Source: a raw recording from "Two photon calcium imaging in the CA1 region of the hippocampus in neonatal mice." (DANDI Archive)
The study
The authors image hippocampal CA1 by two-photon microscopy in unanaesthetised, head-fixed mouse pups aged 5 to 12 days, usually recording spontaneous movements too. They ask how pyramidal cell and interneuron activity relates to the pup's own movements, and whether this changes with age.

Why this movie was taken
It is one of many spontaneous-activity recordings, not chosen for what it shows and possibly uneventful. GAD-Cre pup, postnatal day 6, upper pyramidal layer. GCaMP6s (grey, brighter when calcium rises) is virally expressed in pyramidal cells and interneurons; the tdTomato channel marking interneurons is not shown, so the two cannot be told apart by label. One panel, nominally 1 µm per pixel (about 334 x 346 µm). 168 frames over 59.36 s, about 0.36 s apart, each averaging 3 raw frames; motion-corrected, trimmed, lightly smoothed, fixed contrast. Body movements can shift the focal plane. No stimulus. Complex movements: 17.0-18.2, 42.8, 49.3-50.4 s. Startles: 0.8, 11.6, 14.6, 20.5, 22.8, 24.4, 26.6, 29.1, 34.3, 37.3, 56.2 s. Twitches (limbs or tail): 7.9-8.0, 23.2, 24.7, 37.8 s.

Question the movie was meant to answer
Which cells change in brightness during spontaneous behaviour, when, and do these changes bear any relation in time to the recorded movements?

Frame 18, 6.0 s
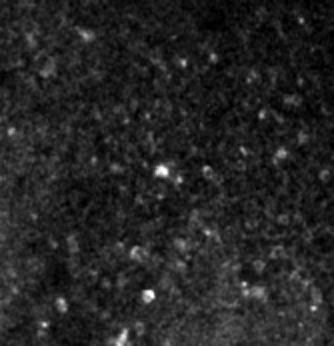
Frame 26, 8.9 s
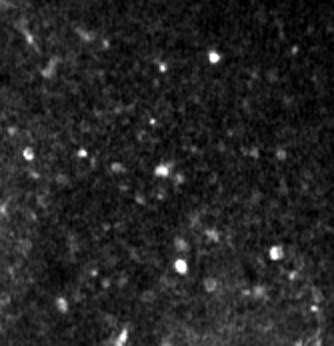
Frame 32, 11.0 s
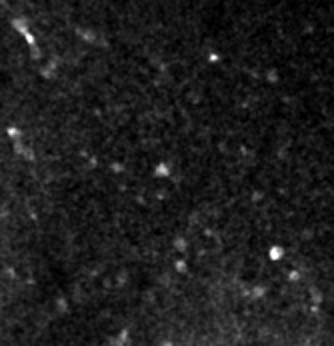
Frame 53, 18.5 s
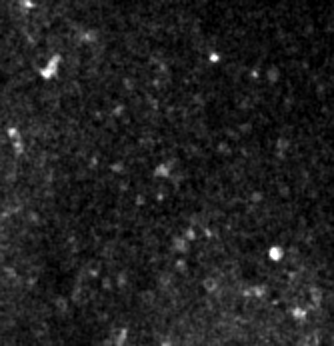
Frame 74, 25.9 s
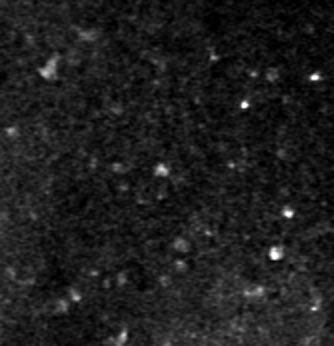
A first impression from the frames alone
Population events without a listed movement fall late in long still periods and run up to the next movement. From the notes and listed times, events at 5-6.5, 32.7-34.1, 42.3 and 54.7-55.5 s fall in four of the five longest movement-free gaps (about 5-7 s). Each is followed by a movement, between about 0.5 and 3 s later. Movements are frequent and such events can only be scored within gaps, so chance and selection could explain much of this. Inference: network excitability may build during quiet until a burst occurs, or hippocampal activity and movement may share an upstream trigger. That would add a pre-movement component to the feedback scheme. The fifth gap, before 49.3 s, shows no comparable event, which is a counterexample.

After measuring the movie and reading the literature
Hippocampal bursts in stillness, busier before movement
In a six-day-old mouse pup, groups of hippocampal cells light up in four of the five longest still periods, and in short clips from other pups the later part of a still period also tends to be the busier one, but whether this leads to movement, follows small unseen movements, or is just recovery from the last response is untested.

First, what was not or could not be tested: cause. The behaviour video, EMG and full sessions are not available here, so missed small movements cannot be excluded. Several tests were devised after seeing the data.

Seen. In this P6 clip, 4 of the 5 longest still gaps hold a population event before the next listed movement, starting at 4.3, 32.3-32.7, 41.9 and 54.7 s; the fifth is nearly silent. Each recruits 20 to 68 of 309 automatic ROIs. Displacement is not startle-sized at three onsets and intermediate at 4.6 s; the one isolated listed twitch is missed by this measure. The events recruit ROIs that overlap movement responses less than chance (0.094 against 0.272).

Against a link to the next movement. A movement follows within 3.6 s of 77% of all moments. The fixed 2 s before isolated movements is not raised here (p 0.12) or in five other movies (0 of 5; pooled p 0.33), although the response after movement is found (pooled p 0.0007). The four event positions do not depart from uniform.

For a link. My first reading was that a post-movement trough alone makes activity late. A test run since does not support that. Beyond 3 s after a movement, the last 2 s are busier than earlier time in 12 of 15 gaps (p 0.005), and in 10 of 13 without this movie (p 0.011). It persists with a 0.6 s guard (p 0.015), weakens with a 1.0 s guard (p 0.059) and without movie 735 (p 0.052). At equal elapsed time, gaps about to end are busier than gaps that continue, with movies mixed. The shape is a plateau over about 4 s, not a run-up. This movie alone contributes 2 gaps, p 0.35.

Processing. Averaging three raw frames blurs time by about 0.36 s and cannot make leads of 0.9-3.6 s. Excerpting leaves 1 to 5 usable gaps per clip and can favour chance. Motion correction could hide small movements. No projection is involved.

In print, movement-free early sharp waves are known (PMC10217913). The source paper, the nearest, reports bursts at P5-6 and a pre-movement rise only at P12. Left as possibly new is a late-gap rise at P5-8.

I commit to ordinary bursts shaped by recovery at about 55%, a pre-movement component at 22%, missed movement or arousal at 20%. Mechanism is inferred throughout.

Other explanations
1. Pre-movement component (CA1 activity or a shared upstream source leads movement), about 22%. For: 10 of 13 gaps in the other five movies, p 0.008-0.011; survives a 0.6 s guard before the movement (p 0.015), a 4 s exclusion (p 0.018) and dropping any one movie (p 0.003-0.052). Against: p 0.059 with a 1.0 s guard; p 0.052 without movie 735; fixed-window test negative; in 12 long gaps the rate is 1.44, 1.10, 1.25 and 1.18 at up to 1, 2, 3 and 4 s before movement and 0.59 at 4-6 s, a broad late plateau and not a run-up. The tests were chosen after seeing the data.
2. Unlisted small movement or arousal preceding the scored movement, about 20%. For: feedback is the known driver; 4.6 s shows intermediate displacement; the one isolated listed twitch is missed by my measure. Against: nothing of startle size at 3 of 4 onsets; the events recruit different ROIs from movement responses (0.094 against 0.272 by chance), though unseen movements of other body parts could do that. Needed test, not possible here: the behaviour video or EMG.
3. Late-scored movement onset, about 2%. It could fit 42.3 s, where the first rise leads by 0.9 s, but not leads of 1.5-3.6 s.
4. Focus or motion artefact, below 1%: shift at most 0.2 px, different cells each time, decay over seconds.

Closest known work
PMC9363116 (passages opened) is nearest: same data set; bursts at P5-6, activity after movement, a rise about 1 s before movement at P12. Left as new: only a possible late-gap rise at P5-8 after at least 3 s of stillness, not tested there in the passages read.
PMC10217913 (passages opened): neonatal rat; states early sharp waves may arise without accompanying movements and persist, dissociated from movement, after supracollicular transection. Movement-free events are therefore known; their timing before the next movement is not addressed in the passages read.
PMC9762703 (passages opened): two-photon CA1 network bursts in neonatal mice, mostly under nitrous oxide; cites sharp-wave-independent events. No alignment to movement onset seen.
PMC11082381 (passages opened): entorhinal events precede early sharp waves and are triggered by movements.
PMC6374346 and PMC6281370: seen in search, not opened.

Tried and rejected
All measurements, including those that disagree:
- Thirds-of-gap test against circular shifts: main p 0.0007, others p 0.03; p 0.09 and 0.15 without excluding the first 2 s. Not accepted alone, because shifts destroy the post-movement trough.
- Rotation inside the gap after 2 s: main 4 of 5 gaps, p 0.009; others 11 of 15, p 0.008. After 3 s: main 2 of 2 gaps, p 0.35; others 10 of 13, p 0.011.
- Window -1 to -0.2 s pooled: p 0.033 with this movie, 0.12 without.
- Main pre-movement window by other signals: thresholds 3, 6, 8 give p 0.15, 0.18, 0.19; rise in mean brightness gives p 0.07, but there the positive control also weakens to 0.057.
- Earlier statement that six of six movies are busier late: true of a check, but nearly equal in 734 (0.70 against 0.66).
- Row-to-column noise as a motion marker: drifts, does not track movements.
- Horizontal streaks in frames 93-94: inconclusive.
- A single repeated movement-free ensemble: rejected, overlap below chance.

